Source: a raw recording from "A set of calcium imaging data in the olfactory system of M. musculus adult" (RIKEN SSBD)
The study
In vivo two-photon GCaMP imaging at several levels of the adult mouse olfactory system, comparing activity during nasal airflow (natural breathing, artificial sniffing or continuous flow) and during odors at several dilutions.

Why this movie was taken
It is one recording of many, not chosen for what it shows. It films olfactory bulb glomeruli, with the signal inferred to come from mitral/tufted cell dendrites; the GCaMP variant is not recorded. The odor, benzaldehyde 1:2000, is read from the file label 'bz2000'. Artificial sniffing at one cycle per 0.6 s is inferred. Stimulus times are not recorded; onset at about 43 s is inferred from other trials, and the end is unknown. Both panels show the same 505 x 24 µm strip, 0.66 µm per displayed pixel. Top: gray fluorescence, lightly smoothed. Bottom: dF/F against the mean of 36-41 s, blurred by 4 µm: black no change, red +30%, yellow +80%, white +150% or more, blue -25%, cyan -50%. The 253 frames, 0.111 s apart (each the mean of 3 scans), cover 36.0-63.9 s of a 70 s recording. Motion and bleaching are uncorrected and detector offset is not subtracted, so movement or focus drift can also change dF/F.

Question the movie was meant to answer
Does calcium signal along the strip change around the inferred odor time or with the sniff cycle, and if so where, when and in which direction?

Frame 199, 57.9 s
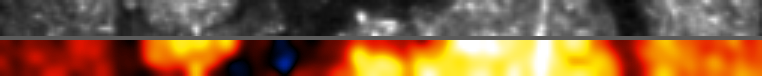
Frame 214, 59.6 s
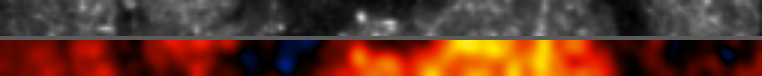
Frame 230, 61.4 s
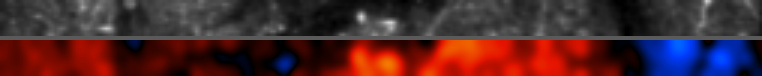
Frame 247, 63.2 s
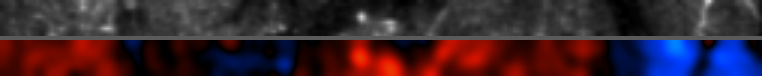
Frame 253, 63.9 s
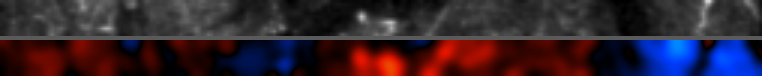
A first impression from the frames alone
A suppressed, sniff-following glomerulus steps above its pre-odor level within about 0.3 s. Frames: this glomerulus holds near -15%, partly recovers, then goes from about -12% at 55.7 s to +9% at 56.0 s. It averages about +13 to +15% for the next few seconds and its 0.6 s swing returns. The change fills the glomerulus evenly up to its border. Established: suppressed mitral/tufted calcium can reflect reduced glutamate input or local inhibition. Inference: an overshoot above the original airflow-driven level is more than simple release. It could be post-inhibitory rebound, recovery of sensory axons from odor antagonism at the receptor or from presynaptic inhibition, or a change in airflow when the valve switches. Receptor antagonism is worth considering because the rhythm itself was weakened while odor was probably present.

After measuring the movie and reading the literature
Odor-silenced glomerulus rebounds above its starting level
In one recording from a mouse's smell center, the one glomerulus that dimmed while a benzaldehyde odor was probably present rose within about one sniff to above its starting brightness when the odor seemed to end, and stayed there for the remaining 8 seconds; why it did so was not tested.

First, the limits. This is one suppressed glomerulus in one odor trial. No odor repeat, blank valve, or airflow trace exists here, so the cause is untested. The step itself is solid.

The glomerulus at the far left of the strip is one that air alone drives. Before odor its calcium swings by about 25% with each 0.6 s sniff, and it brightens by 20% in the companion movie when airflow rises. During the benzaldehyde response of its neighbours it does the reverse: its mean falls to about -22% and its swing halves, while its timing within the sniff does not move (83-90 degrees).

At 55.7-55.9 s all four odor-driven regions drop below their predicted cycle, and the suppressed glomerulus starts to rise. With the rhythm removed it is 8 SD above prediction, already over its pre-odor level, by 56.04 s. The cycle mean then climbs for about 2 s to +24% and is still +16% at 61-64 s. The reader's '0.3 s' is fair for the crossing, but part of the raw jump is trough-to-peak. All 16 of 16 sub-blocks are suppressed and then overshoot; the neighbouring gap does not step. Registration, shift-corrected gain and a texture split leave the step intact. Averaging and blur could not make it. Slow drift and texture change are present and could add slightly to the late level.

Airflow rising at the valve is the strongest alternative, since two other airflow-responsive regions also bump upward. Against it, the most airflow-sensitive glomerulus falls and ends at -28% with its rhythm gone, a region that ignores airflow shows the same dip and smaller bump, and the rise is slower than the known airflow step. Odor fatigue could explain the first two, so it stays at about 0.22. Pure lateral inhibition from the filmed neighbours fails after 56.2 s, when two of them brighten too.

Other evidence cuts against a general rule. Of two clearly airflow-driven glomeruli only one overshoots, the one that was suppressed. A small second suppressed spot does not rebound, though drift may affect it. The overshoot is in the mean only; the swing returns to its old size.

The best account is release and rebound at an inferred odor offset. Receptor antagonism and presynaptic inhibition both fit the suppression and are not separated; published glutamate imaging favours a presynaptic site in general. The nearest paper opened reports four of seven odor-inhibited juxtaglomerular cells rebounding at odor end, and mitral off-responses are known. What remains new is one whole airflow-driven glomerulus doing it for at least 8 s. The likely source paper could not be read and may plot this trace.

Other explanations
1. Airflow increase at valve switching (about 0.22). For: A, B and C all rise at 56-58 s, and all three rise to airflow in the other movie; it would need no rebound at all. Against: E, the most airflow-sensitive, drops at 55.7 s, only partly recovers (74 to 85%) and ends at -28% with its rhythm gone; D, insensitive to airflow (+4%), shows the same dip and a smaller bump; A's swing is not enlarged (but it barely enlarges in the airflow movie either, 26 to 28%, so this does not discriminate); A rises more slowly (25-75% in about 0.8 s against 0.24 s for the airflow step) and is still high after 4 s, when the airflow response has returned to about zero. Not excluded: E and D could be odor-fatigued, and a gradual or lasting flow change would look slower. A blank valve trial is needed.
2. Focus, motion or bleaching (about 0.05). Against: 16 of 16 blocks step together, gain survives shift correction, gap unchanged, E has opposite sign. For: slow texture change and drift that begins to reverse near 55.9 s; two small bright spots dim slowly.
3. Pure release of lateral inhibition from the filmed glomeruli (about 0.03 as the full account). For: A's slow recovery anticorrelates with B, C, D (-0.71 to -0.87, but these are monotonic trends; with E it is +0.12). Against: A keeps rising while B and C rise again after 56.2 s, and overshoots while C and D are still strongly active. Inhibition from unseen glomeruli remains possible.
4. Mechanism within the best account: receptor antagonism lifted, or presynaptic GABA-B/D2 inhibition lifted. Both predict a smaller swing at constant phase, as seen. Neither alone explains a mean above the original level. Untested.

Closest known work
PMC3578271 (opened by passages): nearest. Odor-inhibited juxtaglomerular neurons resume firing rapidly at odor end, and 4 of 7 rebound above the prestimulus rate; separate OFF cells exist. Same: inhibition then overshoot at offset, glomerular layer, mouse. Differs: single interneurons and 2 s pulses. Left as new: the same sequence in one whole airflow-driven glomerulus (M/T label inferred), with the sniff swing halved at constant phase and an overshoot lasting at least 8 s.
PMC4219419 (opened by passages): mitral cells occasionally show off-responses to long odors (citing Davison & Katz 2007, Kato 2012); none in almost 1000 tufted cell-odor pairs. Differs: somata, not tied to airflow rhythm.
PMC6397952 (opened by passages): M/T cells selective for concentration decrements on a single-sniff timescale. Differs: spiking, concentration steps.
PMC8059884 (opened by passages): suppressed M/T calcium nearly always accompanied by suppressed glutamate input, favouring a presynaptic site. No rebound report in passages seen.
PMC7335155 (opened by passages): widespread odor-odor antagonism in sensory neurons; antagonism of airflow drive not examined in passages seen.
PMC13116878 (opened by passages): airflow-maintained basal glomerular activity; mentions inhibited glomeruli.
PMC11908152 (opened by passages): suppressed M/T glomeruli and interglomerular inhibition; no rebound in passages seen.
PMC6597857 (opened by passages): M/T suppression, including by clean-air inhalation.
PMC4585128 (abstract opening only): habituation after prolonged odor reflects reduced peripheral input; relevant to E falling below baseline.
Inagaki 2020 Cell Rep: seen only as a citation; not read.

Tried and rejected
Repeated or spliced frames: none at the step. Motion: registration with a positive control (3 px shift recovered as 2.9) finds no jump; gain fitted together with shift derivatives keeps the step. Focus: sharpness in A changes gradually, 0.094, 0.103, 0.118, 0.133, following brightness; a small contribution is not excluded. Averaging and excerpting: 3-scan means (0.111 s), light smoothing and the 4 um blur cannot create a 10-frame step in a 75 um wide region or carry it across the gap; the 0.6 s cycle means do smear timing, so onset was taken from single frames against a periodic fit. The 36-41 s baseline is short: the level drifted to -5% by 41-43.3 s, which makes the overshoot larger, not smaller, relative to the last pre-odor seconds. Anything before 36 s or after 63.9 s is outside the excerpt, so slow drift before and eventual return cannot be judged. Saturation: none in A. Gap2 dF/F discarded because F0 is near zero. Phase difference between movies ignored (scan and sniff not aligned). Ten searches of open papers found no report of a whole airflow-driven M/T glomerulus overshooting after odor suppression.

